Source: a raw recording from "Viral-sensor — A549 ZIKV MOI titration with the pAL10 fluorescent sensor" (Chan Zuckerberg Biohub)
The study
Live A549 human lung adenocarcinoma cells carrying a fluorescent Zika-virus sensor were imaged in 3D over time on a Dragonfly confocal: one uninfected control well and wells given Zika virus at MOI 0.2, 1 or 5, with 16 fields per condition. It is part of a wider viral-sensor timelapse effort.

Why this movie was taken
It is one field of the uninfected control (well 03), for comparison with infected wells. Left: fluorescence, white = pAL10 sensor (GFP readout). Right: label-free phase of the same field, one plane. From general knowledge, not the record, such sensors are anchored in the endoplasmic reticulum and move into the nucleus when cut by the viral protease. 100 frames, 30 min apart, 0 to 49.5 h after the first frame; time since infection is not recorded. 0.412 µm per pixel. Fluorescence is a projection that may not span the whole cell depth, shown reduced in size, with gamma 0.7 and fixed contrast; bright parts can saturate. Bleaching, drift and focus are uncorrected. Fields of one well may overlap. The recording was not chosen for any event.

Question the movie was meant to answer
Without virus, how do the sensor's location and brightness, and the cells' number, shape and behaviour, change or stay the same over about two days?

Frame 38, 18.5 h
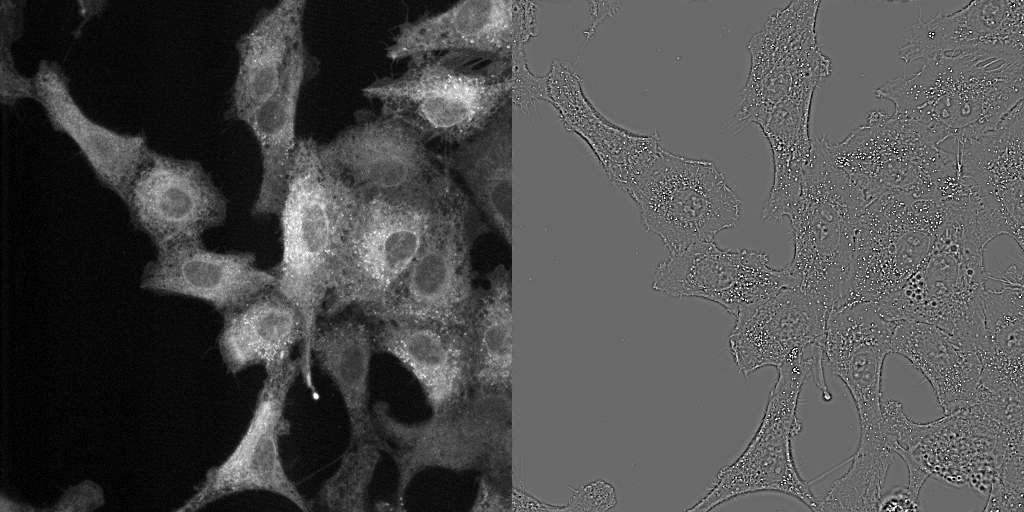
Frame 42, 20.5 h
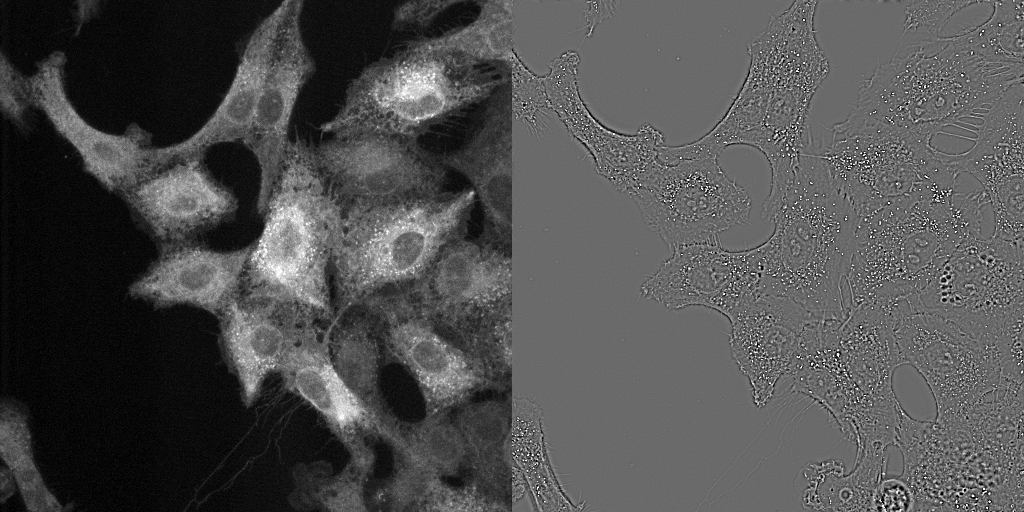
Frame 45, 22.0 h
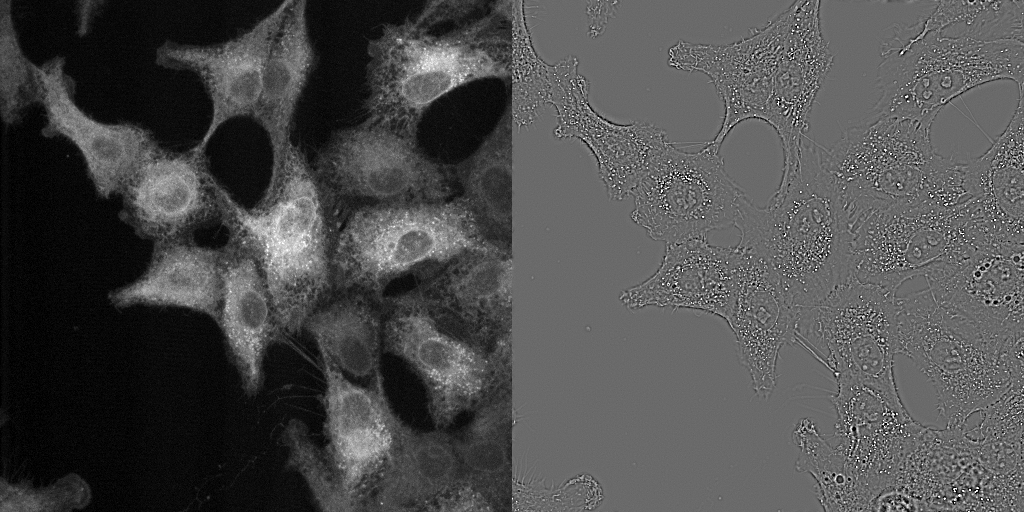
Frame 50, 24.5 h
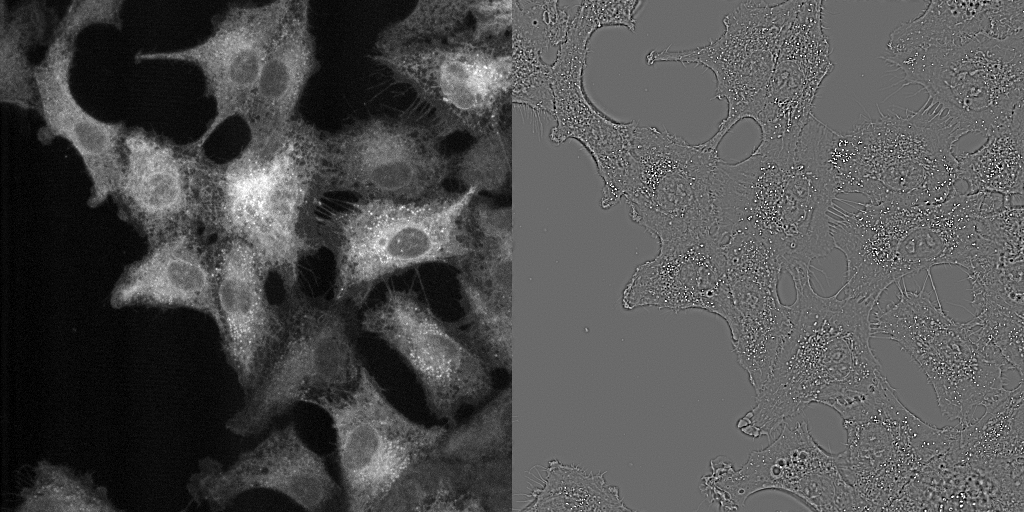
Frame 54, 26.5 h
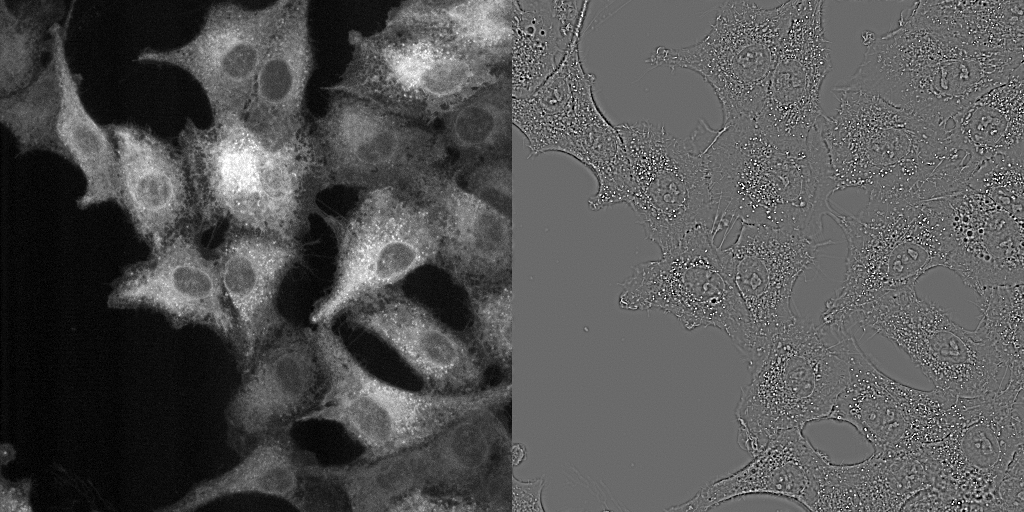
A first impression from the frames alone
A ringed body beside a nucleus may precede a dark void, then a bright spot, in one slow-cycling cell. Seen: the nucleus looks lobed at 15.5-16.5 h. From about 18.0 h the nucleus is oval with a small rimmed body beside it, still there at 24.5-25.0 h. At 28.0 h a sharply dark round void lies in the cytoplasm near the nucleus. A compact bright spot is hinted at beside the nucleus around 30.0-32.5 h and is steady from about 35.5 h. The notes put this cell's cycle at about 36 h, the longest of the four followed. Established: micronuclei can rupture and be invaded by ER, and nuclear damage can slow the cycle in p53-competent cells. Inference: a micronucleus or pinched-off nuclear lobe may have collapsed and filled with sensor-bearing ER. The ring, void and spot are not tracked as one object, and the void may be unrelated.

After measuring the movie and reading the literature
Small side nucleus may become a bright spot
In one uninfected cell a small membrane-ringed body beside the nucleus, possibly a micronucleus, stopped being visible and about two and a half hours later a bright clump of the sensor appeared near the same place, but nothing links the two directly and the dark hole seen in between was a different object.

The tests this idea needs, a DNA marker, a nuclear-import or rupture reporter and the z-planes, are not in the data. What follows is one cell, with no count of comparable rings.

The cell divides at frame 20 and again at frame 93, 36.5 h apart. Small ringed bodies are visible beside its nucleus at frames 25 and 28, and one was measured in 14 of 18 frames from 38 to 55. Its rim is bright, its core dimmer than cytoplasm but always brighter than the nucleus, and phase shows a smooth rimmed body. A micronucleus is the likeliest identity, but an ER-wrapped vacuole is not excluded.

The ring is not visible at frames 56-59. At frame 60 a bright spot appears at 11.4 µm and 134 degrees from the nuclear centre; the ring was last at 10.9 µm and 152 degrees. Because both lie on the secretory side, this match is weak evidence. The spot is detected 25 times in 33 frames, unsteady at first, steady from frame 72 as the first reader said, saturating at 74-84, and last seen at frame 92. A bright patch at frame 93 leaves its fate in mitosis open.

The proposed void step is wrong. The frame-57 void is darker than the nucleus, lies much farther out, and coincides with a phase-dark droplet or vacuole that persists while the spot is elsewhere. Its fluorescence contrast fades while the phase body stays. That also warns that the ring could have left the projection without any rupture. Whole-frame sharpness and shifts show no jump, but local depth is untestable.

The leading account is a micronucleus whose envelope failed and filled with ER. Fixed cancer cells show both appearances (PMC6465242), and rupture is common in cultured cells (PMC8605325). The rival, slightly more probable in my estimate, is coincidence with an independent ER whorl or aggregate. None of four other control movies shows the sequence, but only spots could be searched there; one contains a bright nuclear spot beside a vacuole with no ring-to-spot change, and a neighbour in the main movie has a bright clump in mitosis. A daughter's ringed body at frames 96-99 suits a micronucleated lineage, but its core is hardly darker than its surroundings.

So ring, void and spot are all seen. Their being one history is not shown, the void is excluded from it, and any effect on the cycle is untested.

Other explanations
1) Coincidence: the ring left the projected depth and an independent ER whorl, aggregate or inclusion formed nearby. For: the gap, the unsteady start, the migration from 134 to about 1-27 degrees, bright clumps elsewhere (neighbour in mitosis at f62; spot in another field). Against: close timing and place. About 45%. 2) Ring is an ER-wrapped vacuole, endosome or gap beside a droplet. For: no DNA marker, core brighter than nucleus, droplet nearby at f50-51, vacuoles in another field. Against: known vacuole and void are darker than nucleus, phase looks smooth with a rim. About 30%. 3) Projection or focus makes the ring's disappearance: cannot be excluded, and is part of rival 1; it does not explain a spot that saturates and is steady for about 10 h. 4) Ring, void and spot as one object: rejected. These overlap and do not sum to 1.

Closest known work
Nearest, opened at passages: PMC6465242. In cancer cells nearly all CHMP7-positive micronuclei are invaded by ER, with PDI signal much more intense than over the rest of the cell; PDI-excluded ones have ER at the boundary only. Same: both appearances. Differs: stained for DNA and PDI, whereas here one unmarked body is followed live. Left as new: at most one possible live ordering of the two states with this sensor. PMC8605325 (opened at passages): persistent micronuclear rupture is frequent in cultured cells. PMC8080619 (opened at passages): rupture review citing Hatch et al. 2013 on micronuclear envelope collapse, which I did not open. Abstracts only: PMC2851613, PMC7502055, PMC9968706, live micronucleus fates, the first reporting that micronucleated cells often give daughters with additional micronuclei; PMC9640912, ER reporter of dengue infection.

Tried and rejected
Void as a link: rejected. Loose spot tracker swamped by puncta. First ring template missed the known ring, so its negative is void; the looser one found it but was unspecific. Nucleus segmentation is unreliable at f36, f38, f45-49, f59, f84. A check rows f36, f46 and the spot rows f72-73 were off-centre, and its nucleus samples for spot rows around f72-79 were misplaced; none is relied on. Loss of the spot at mitosis is unresolved: a bright patch at the cell edge at f93 could be the spot displaced. No cycle-length comparison was made.

